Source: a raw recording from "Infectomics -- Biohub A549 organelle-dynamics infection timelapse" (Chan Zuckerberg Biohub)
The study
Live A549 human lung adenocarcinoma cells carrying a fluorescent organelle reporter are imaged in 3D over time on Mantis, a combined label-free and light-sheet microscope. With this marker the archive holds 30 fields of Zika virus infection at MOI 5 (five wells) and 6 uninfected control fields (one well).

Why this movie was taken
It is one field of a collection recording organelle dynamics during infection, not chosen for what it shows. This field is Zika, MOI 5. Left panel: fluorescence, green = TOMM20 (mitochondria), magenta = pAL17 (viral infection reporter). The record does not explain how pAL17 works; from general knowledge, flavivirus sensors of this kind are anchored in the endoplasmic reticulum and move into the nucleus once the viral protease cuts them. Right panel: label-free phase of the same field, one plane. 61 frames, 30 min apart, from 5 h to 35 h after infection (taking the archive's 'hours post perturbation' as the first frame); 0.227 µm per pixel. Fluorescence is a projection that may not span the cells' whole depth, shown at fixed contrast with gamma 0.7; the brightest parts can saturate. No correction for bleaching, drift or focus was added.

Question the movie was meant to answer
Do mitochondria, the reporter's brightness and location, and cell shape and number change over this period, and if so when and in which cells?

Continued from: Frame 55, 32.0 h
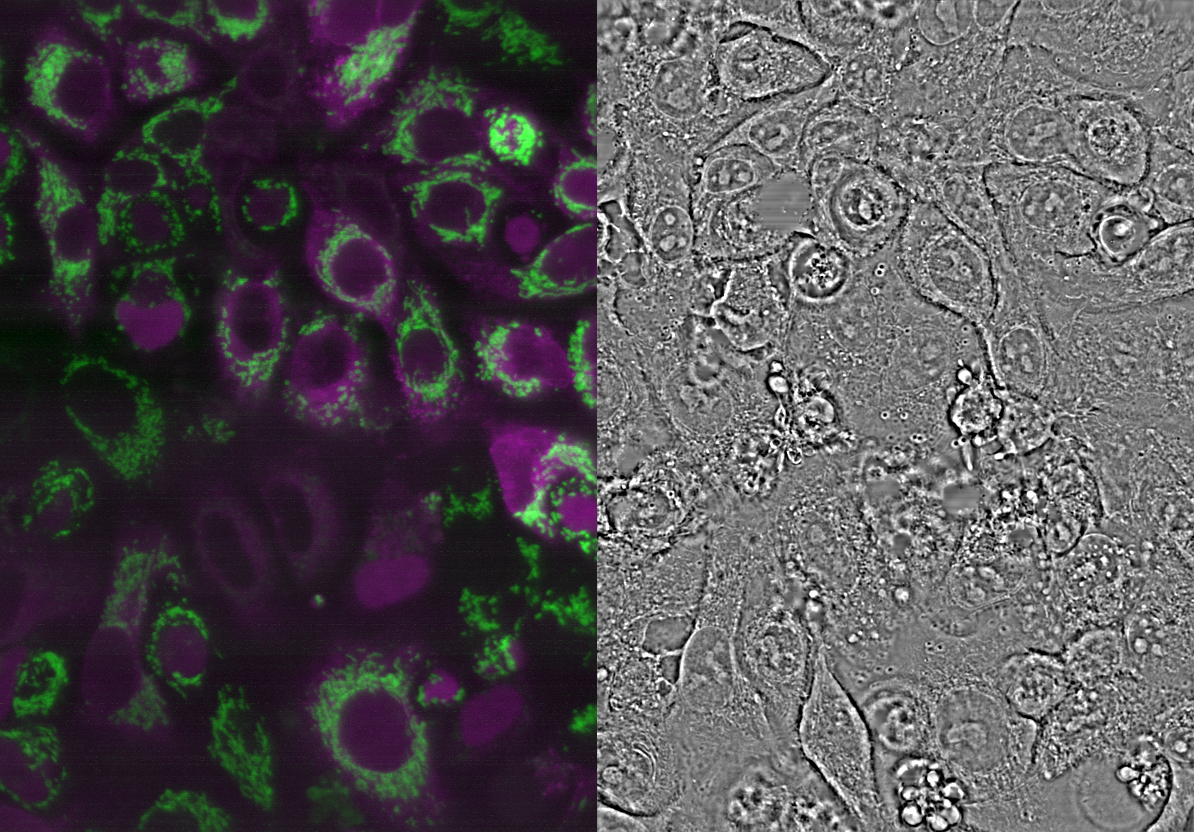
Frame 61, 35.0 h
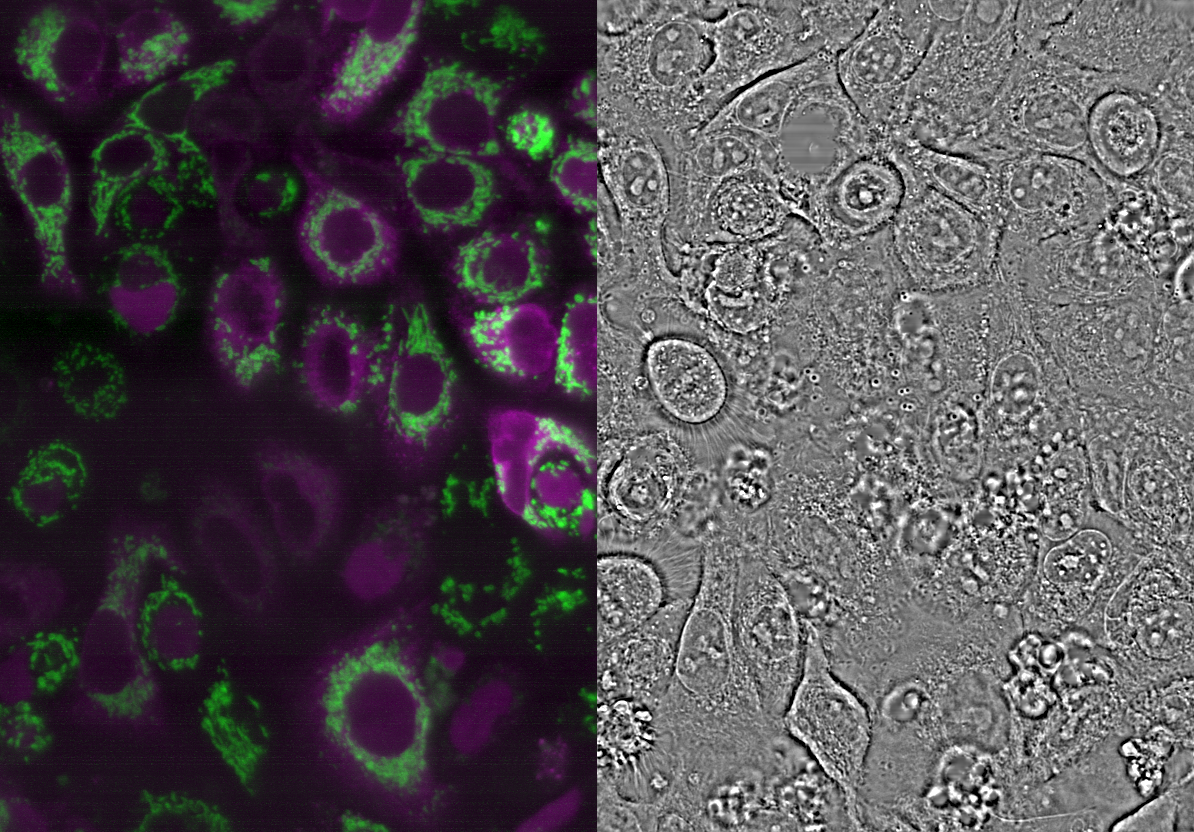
Death and division run side by side to the end, so infection has not visibly abolished mitosis even at 35 h. At the right edge, a cell with a one-sided TOMM20 network rounds and disperses its mitochondria by 32.5 h, then becomes two compact TOMM20 rings by 33.0 h; the daughter still fully in view respreads with a diffuse pAL17 nucleus. At the left, a pAL17-poor cell, flat at 34.5 h, is an oval with retraction fibres and scattered short mitochondria at 35.0 h, probably in mitosis.

Just above the dividing right-hand cell, a rounded pAL17 body with little TOMM20, probably the former slow protease candidate, puts out blebs by 33.0 h and has broken up, with most of its signal gone, by 34.0–34.5 h, consistent with apoptosis. A small pAL17-filled cell beside the large ringed one also fragments by 34.0 h. Yet a cell on the left whose nucleus filled by about 14 h is still alive, its nuclear signal near three times its cytoplasm, so filling does not fix the time of death. The upper-right cell keeps its mitochondrial ball without dividing or blebbing, so stress remains likely.

Most survivors retain perinuclear TOMM20 networks, and some still hold more pAL17 in cytoplasm than nucleus. Mitochondrial collapse therefore follows individual deaths rather than sweeping the sheet.

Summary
A549 cells keep cycling while a growing minority die. TOMM20 marks mitochondria that dividing cells disperse, share between daughters and regather around the new nuclei; daughters often respread within 30–60 minutes. Divisions cluster at 6.5–13 h and continue at least to 33 h, with another probable mitosis at 35 h. The first convincing death is at 15.5 h. Losses increase from about 19 h, with a burst of neighbouring deaths at 30.5–31.5 h; blebbing cells lose both markers, probably by apoptosis. Survivors move into the space and mostly keep perinuclear mitochondria.

pAL17 shifts into a subset of nuclei between about 12 and 20 h. In single cells the nuclear-to-cytoplasmic ratio climbs from 0.5–1.0 to 1.5–2.7, and in several the nucleus itself brightens while the field dims. Others, such as the large ringed cell in the lower centre (0.5–0.7 throughout), never respond. This fits release by viral protease; a dengue sensor of this design enters the nucleus from about 8 h, half-maximal near 14 h [PMC9640912]. Re-import after mitosis only restores the mother's level, so it does not explain the rise.

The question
Largely yes. Mitochondria, cell shape and survival change mainly in individual dividing or dying cells: compare 6.5–7.5, 12.0–12.5 and 23.0–24.0 h for division, and 15.5, 19.5–20.0, 23.5, 25.5 and 30.5–31.5 h for death. pAL17 location changes from about 12–14 h: about 5% of ringed nuclei exceed their cytoplasm by more than 1.3-fold at 5 h and 17–21% at 17–21 h, against 0–9% in two uninfected fields at all times sampled. Those fields show no comparable death: coarse, bleb-like phase texture covers no more than about 3.5% of them throughout, but rises here from 4% at 12–15 h to 13–16% after 25 h, and similarly in another infected well. Nuclear filling and death are therefore probably caused by infection, although the controls are a single well whose fields may overlap. By contrast, overall dimming, loss of cytoplasmic pAL17 puncta and the change from long threads to shorter mitochondria all occur in the uninfected fields too, so they cannot be credited to Zika; bleaching, light or crowding may cause them. Detectable TOMM20 rings fall from about 60–80 to 44 here, while they rise or hold steady in the controls. The timing of infection in each cell still needs an independent viral marker.

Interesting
First, nuclear filling and death are only loosely coupled. A cell on the left fills by about 14 h and is alive at 35 h with nuclear signal near three times its cytoplasm, while a pAL17-dark cell at the left edge dies at 20.0 h and one with cytoplasmic pAL17 dies at 27.5 h. I am sure of these cases; why they differ is open. Low reporter expression, different cell defences or bystander killing could explain it; viral antigen and caspase markers in the same cells would test it.

Second, the two rounded neighbours at 5 h stay compact beyond 14 h with nucleoli and TOMM20 rings and never divide; at least one similarly placed round cell remains to 35 h. Rounding alone need not mean mitosis or death. They may be poorly attached or lie on other cells; 3D stacks and a DNA or adhesion marker would test it.

Third, several central neighbours die within about an hour. Shared infection timing, secreted death signals or local light stress could synchronise them. Light alone is less likely, since uninfected fields imaged the same way survive. Clustering is suggestive only; compare death positions with random expectation across fields, and test caspase or cytokine blockade.

